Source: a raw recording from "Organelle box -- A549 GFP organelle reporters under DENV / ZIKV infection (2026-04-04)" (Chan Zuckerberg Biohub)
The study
Live A549 human lung adenocarcinoma cells, each well carrying one GFP-tagged organelle marker, were filmed by spinning-disk confocal uninfected, with dengue virus or with Zika virus.

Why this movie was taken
It is one of 9 fields from the dengue well (A5) of the PNPLA2 line; Zika (A6, 9 fields) and uninfected (A4, 8 fields) wells were filmed the same way. The collection was made to follow organelles over time under each condition; this field was not chosen for what it shows. Left: GFP-tagged PNPLA2, a marker for lipid droplets, as a maximum projection that may miss part of the cells' depth, reduced in size, gamma 0.7, fixed contrast; the brightest parts can saturate. Right: label-free phase, one plane, same field. 0.352 µm per pixel. Five frames, at 0, 6, 12, 18 and 24 h after the first; filming began a few hours after virus was added, dose not given. No channel reports which cells are infected. Cells can move, divide or detach unseen between frames. Bleaching, drift and focus are uncorrected. There is one well per condition, and its fields may overlap.

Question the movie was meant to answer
Do the PNPLA2-GFP signal and the cells' number, shape or texture in phase change over 24 h in the dengue well, and if so when and in which cells?

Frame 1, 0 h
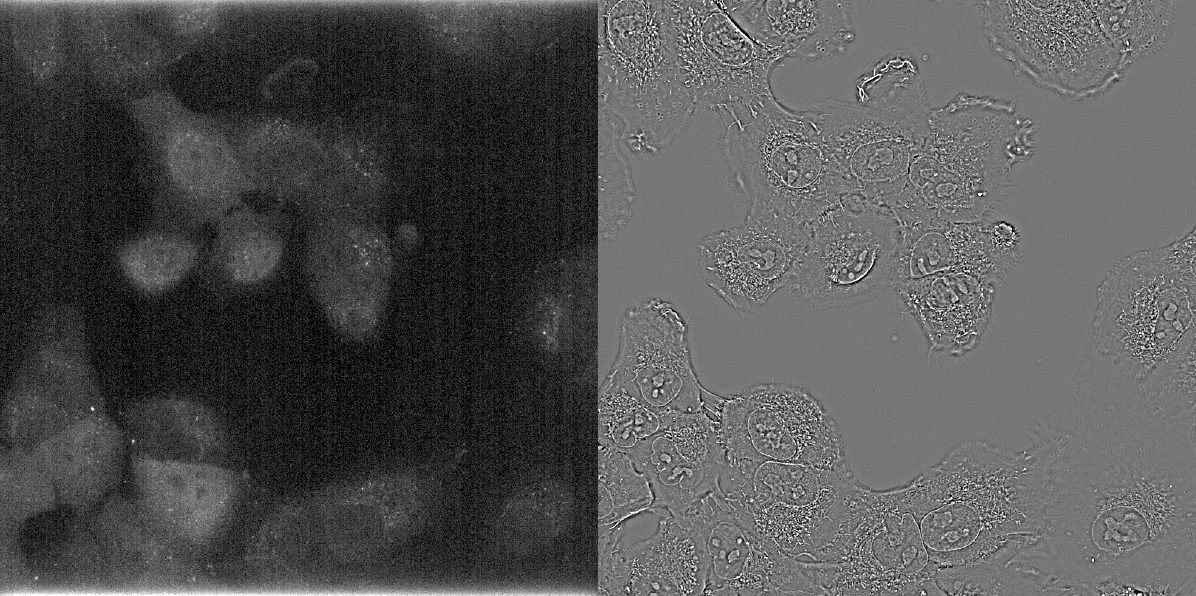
These A549 lung epithelial cells carry GFP-tagged PNPLA2 (adipose triglyceride lipase), the enzyme that starts breaking down the triglyceride stored in lipid droplets. The lipase moves between cytosol, ER and droplet surface, where its co-activator ABHD5 boosts it and G0S2 restrains it, so puncta report lipase gathered on droplets and haze reports the rest. In other work, dengue replicates on remodelled ER and its capsid protein coats droplets, whose number can rise with infection [PMC2760139], while dengue-induced autophagy can consume droplets to feed β-oxidation [PMC3185800]. The experiment asks whether the lipase's level or placement, or the cells' health, shifts over a day.

At this point most of the lipase appears dispersed: expressing cells show a faint haze with only sparse, fine puncta, clearest beside the nucleus in a few cells. Levels differ between neighbours, though cell thickness also affects the projected signal. One bright cell has dark, nucleolus-like spots within its glow, suggesting some GFP in the nucleoplasm, whereas the cell above it has a dimmer nuclear area.

In phase, most cells are flat and spread in islands around open ground, with intact nuclei, prominent nucleoli and granular cytoplasm. Several island margins end in thin lamellae, and one crumpled crescent beyond a cell is probably the upfolded, ruffling tip of such a lamella, carrying a thin arc of lipase haze. There is no widespread damage. Any infection is probably early, and cannot be assigned to particular cells.

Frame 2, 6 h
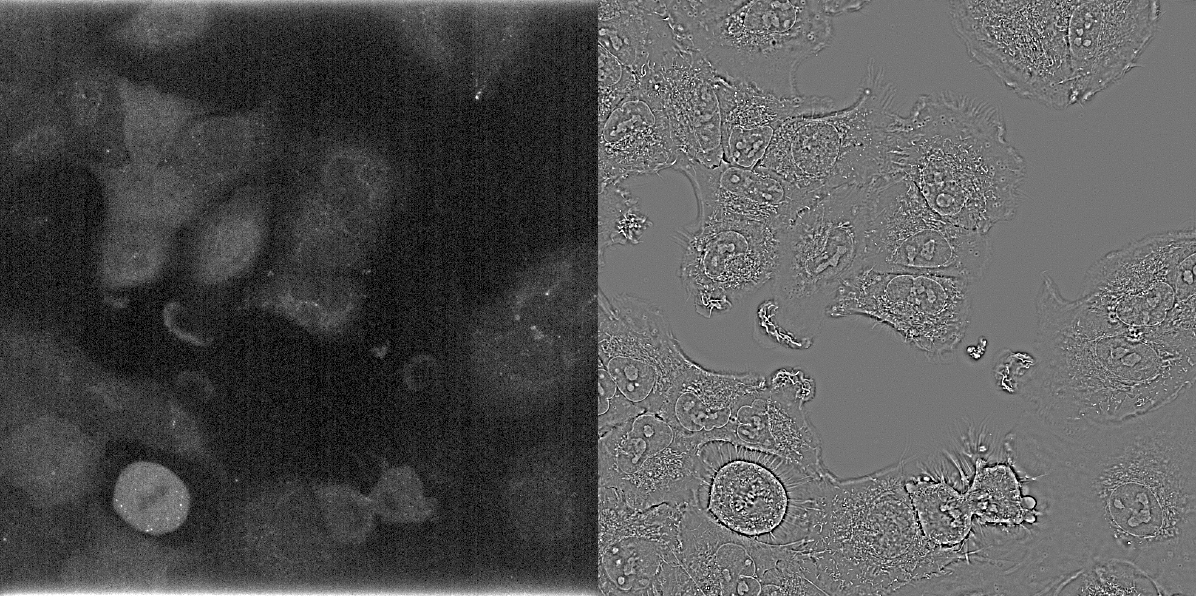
The cells are still cycling, so any infection here has not stopped proliferation across the field. One cell, probably the brightly expressing one seen earlier, has rounded up for mitosis, leaving retraction fibres anchored around it. The dark bar across its lipase haze is probably a metaphase plate seen edge-on, with condensed chromosomes excluding the protein. Its greater brightness probably reflects a thicker, rounded cell more than new lipase. Nearby, two small cells joined at a narrow waist, with blebs and fibres, look like daughters just finishing cytokinesis, though cell stress could produce similar blebbing.

The lipase remains mostly diffuse. The cells across the gap now carry several bright puncta beside their nuclei, some lying over refractile beads in phase, so they could be lipase on large droplets. A few more sit near the edge of the mitotic cell, but there is no field-wide gathering on droplets. Islands have shifted and spread, and cover has risen from roughly two-thirds to over three-quarters of the field. Crumpled, weakly fluorescent crescents lie at the ends of thin lamellae and are probably ruffling or folded cell margins. One small compact clump in open ground may be debris. Neither these nor the divisions can be tied to dengue.

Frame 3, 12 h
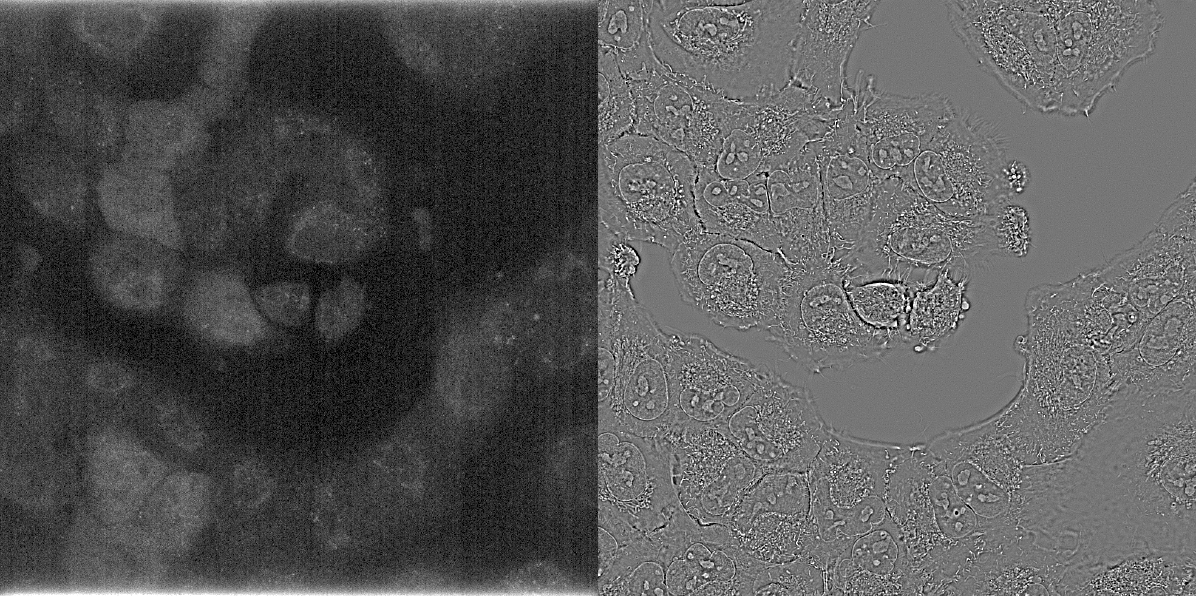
The population is still growing and closing its gaps, so any dengue infection has not caused widespread death or stopped division. The metaphase-like cell has gone; two adjacent, moderately bright cells near its old site are probably its daughters. Their haze is about a quarter weaker than that of the rounded parent, as expected when the same lipase spreads through thinner cytoplasm. Where the blebbing pair lay, two intact nuclei now press against each other in flat cytoplasm, favouring completed mitosis over lethal stress. No boundary is clear between them, so they could be sister cells still closely apposed or one binucleate cell, and six hours unseen leaves their identity uncertain.

Another compact, touching pair at the upper island's edge may be newly divided. The lower cells now form a continuous sheet along a smooth concave margin, probably spanned by contractile actin as well as advancing by spreading.

The lipase remains mainly diffuse, and bright puncta are fewer than at 6 h, so droplets are not progressively recruiting it; bleaching, focus or real loss could each lower the count. In several cells the remaining signal is strongest in the granular cytoplasm beside the nucleus, one edge cell also outlining its nucleus. Granular tufts joined by strands to the island's margin are probably ruffles or blebs.

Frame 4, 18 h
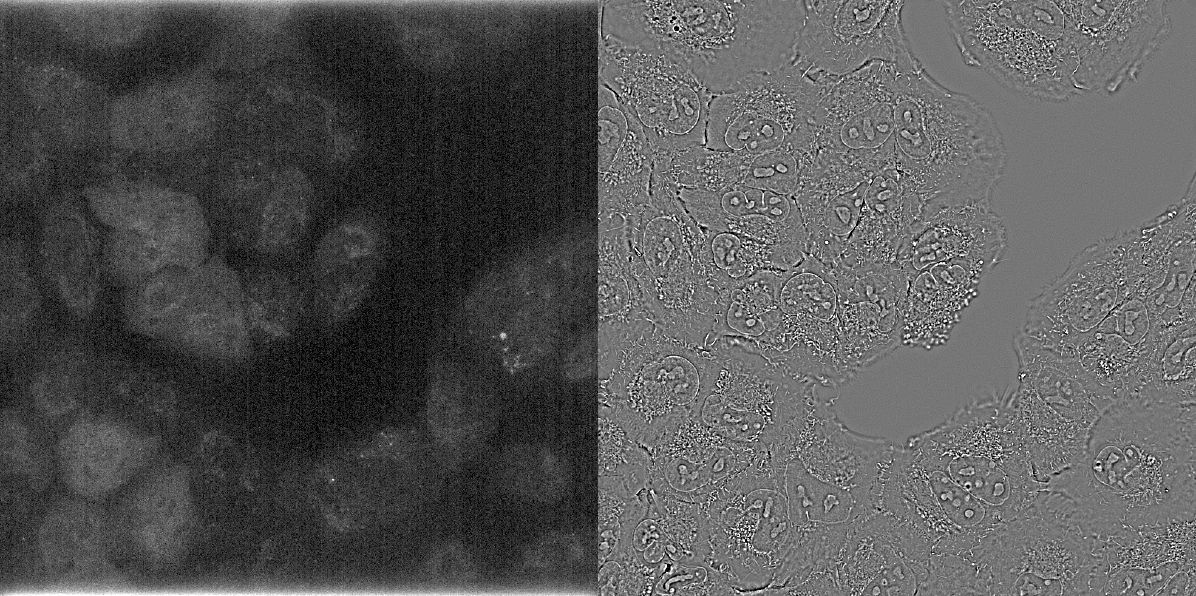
The cells are still crowding together and closing open ground, so any dengue infection has not visibly damaged the sheet as a whole. That does not argue against infection: in other work A549 cells that were all dengue-positive still looked like mock cells at 28 h [PMC3966871]. The upper island now meets the lower sheet along much of its flank. The compact pair at its edge has given way to flatter cells with clear nuclei, consistent with daughters respreading, though one edge cell remains contracted, with coarse beads along its free margin, and may be stressed or blebbing.

The lipase stays mostly diffuse, but in several cells it gathers in the granular cytoplasm beside the nucleus, sometimes as a hollow ring nestled in a nuclear indentation. This is probably ER or other membranes crowded around the cell centre, and similar zones were already present at 12 h. Cells across the gap again carry a cluster of bright puncta. They showed comparable ones at 6 h, so this is fluctuation or movement into view more than new recruitment; droplets, lysosomes or aggregates would all fit. In the lower sheet the two abutting nuclei persist in the blebbing pair's place, flanked by a few puncta, as expected for sisters or a binucleate cell. The slightly weaker haze in the brightest cells could reflect spreading or bleaching. None of this identifies infected cells.

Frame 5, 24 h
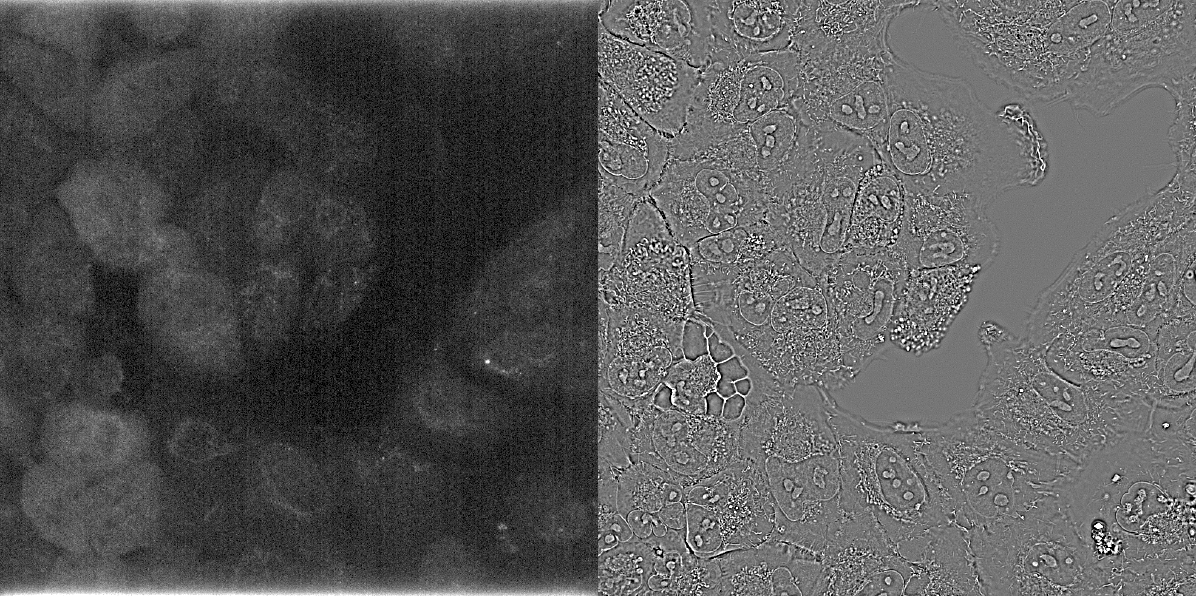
By 24 h the sheet is still largely intact, but one cell within it has changed sharply. A small cell body with a nucleus is now ringed by large, clear, thin-walled compartments, roughly 5 to 13 µm across and packed like foam, and the lipase haze fills the body but falls almost to open-ground level in the compartments. They are probably swollen vacuoles (ER, macropinosomes or endosomes), though gaps left as the cell contracted remain possible, since a neighbour has also pulled back and left taut fibres. Zika can cause massive ER-derived vacuolation in other work [PMC6971992]. Similar foamy cells appear at this time in other fields of this dengue well, which makes a link to infection plausible but not shown.

Several other cells now have coarser, granular cytoplasm, the beaded edge cell persists, and a compact, dark remnant with a few weak puncta on the lower sheet suggests one death. A thick, crumpled rim at one margin is probably a ruffle. Elsewhere the open gap has narrowed. The two abutting nuclei of the lower sheet now lie about 30 µm apart with a cell border between them, so they belong to separate cells, probably sisters.

The puncta across the gap now form one bright spot and a fainter arc around granular cytoplasm beside a nucleus, so they have rearranged without spreading. The lipase remains mostly diffuse, with no field-wide shift onto droplets over the day.

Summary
PNPLA2 (ATGL) starts triglyceride breakdown at lipid droplets, so puncta can report lipase on droplets and haze the pool in cytosol and ER. At 0 h, A549 cells formed spread islands with mostly diffuse lipase and sparse puncta. At 6 h, one bright cell was rounded in probable metaphase, a blebbing pair was probably finishing division, and cells across the gap carried bright puncta. By 12 h both dividing cells had given way to flat cells, the pair as two abutting nuclei, and another compact pair lay at the upper island's edge. The islands joined along much of their flank by 18 h, through spreading, migration and probably division. Lipase was then clearest in granular cytoplasm beside some nuclei, as in some cells at 12 h. At 24 h one cell was ringed by clear compartments, several had coarser cytoplasm, a beaded edge cell persisted and one compact remnant appeared, but most cells kept intact nuclei and nucleoli. The abutting nuclei had by then separated into two cells. Crumpled crescents at margins were probably ruffles, not dying cells.

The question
The movie answers partly. Typical lipase haze above background stayed level over 24 h, and only the brightest cells dimmed slightly, as spreading or bleaching could explain. Bright puncta fell after 6 h, from about 25 to about 10 per field, but they also fell in two uninfected fields, so this need not be dengue. Puncta across the gap fluctuated without spreading. Cell cover rose from about 68% to 90%, mostly by 12 h, and visible nuclei rose from just over 20 to nearly 40, with migration contributing; the uninfected fields filled in too. The change most likely to matter came between 18 and 24 h in phase: a foamy, compartment-ringed cell and more coarsely granular cells. Foamy cells also appeared at 24 h in two other dengue fields and one Zika field, and in neither uninfected field. The rise in coarse texture was modest and only somewhat larger than in uninfected cells. With one well per condition and no infection marker, this suggests an effect of infection without proving it.

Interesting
1. At 24 h, clear compartments that exclude lipase ring one small cell body. They are probably swollen vacuoles, from ER, macropinosomes or endosomes, though retraction gaps remain possible. The structure is clear and its recurrence only in infected fields is suggestive; its cause is uncertain. Membrane, ER and fluid-uptake dyes, frequent z-stacks and viral NS3 staining would separate these.

2. The edge cell's coarse marginal beads at 18 and 24 h lack equally bright lipase puncta, which lie in its interior. They are probably surface blebs or vesicles, or droplets with little lipase. An uninfected field also has coarsely beaded cells, so they need not reflect infection. The mismatch is moderately certain, since phase is one plane and the GFP signal is weak. A neutral-lipid dye with ABHD5 and G0S2 staining, plus a membrane dye, would test this.

3. Lipase gathers beside, rather than around, many nuclei, in a granular zone that at 18 and 24 h sometimes appears as a hollow ring in a nuclear indentation. It could be ER or Golgi-region membranes crowded at the cell centre, or in infected cells membranes displaced by viral replication sites. The position is clear, but uninfected cells show similar zones, so a viral cause is only a guess. ER, Golgi and neutral-lipid dyes with NS3 or double-stranded RNA staining, compared with uninfected cells, would show what is ringed.

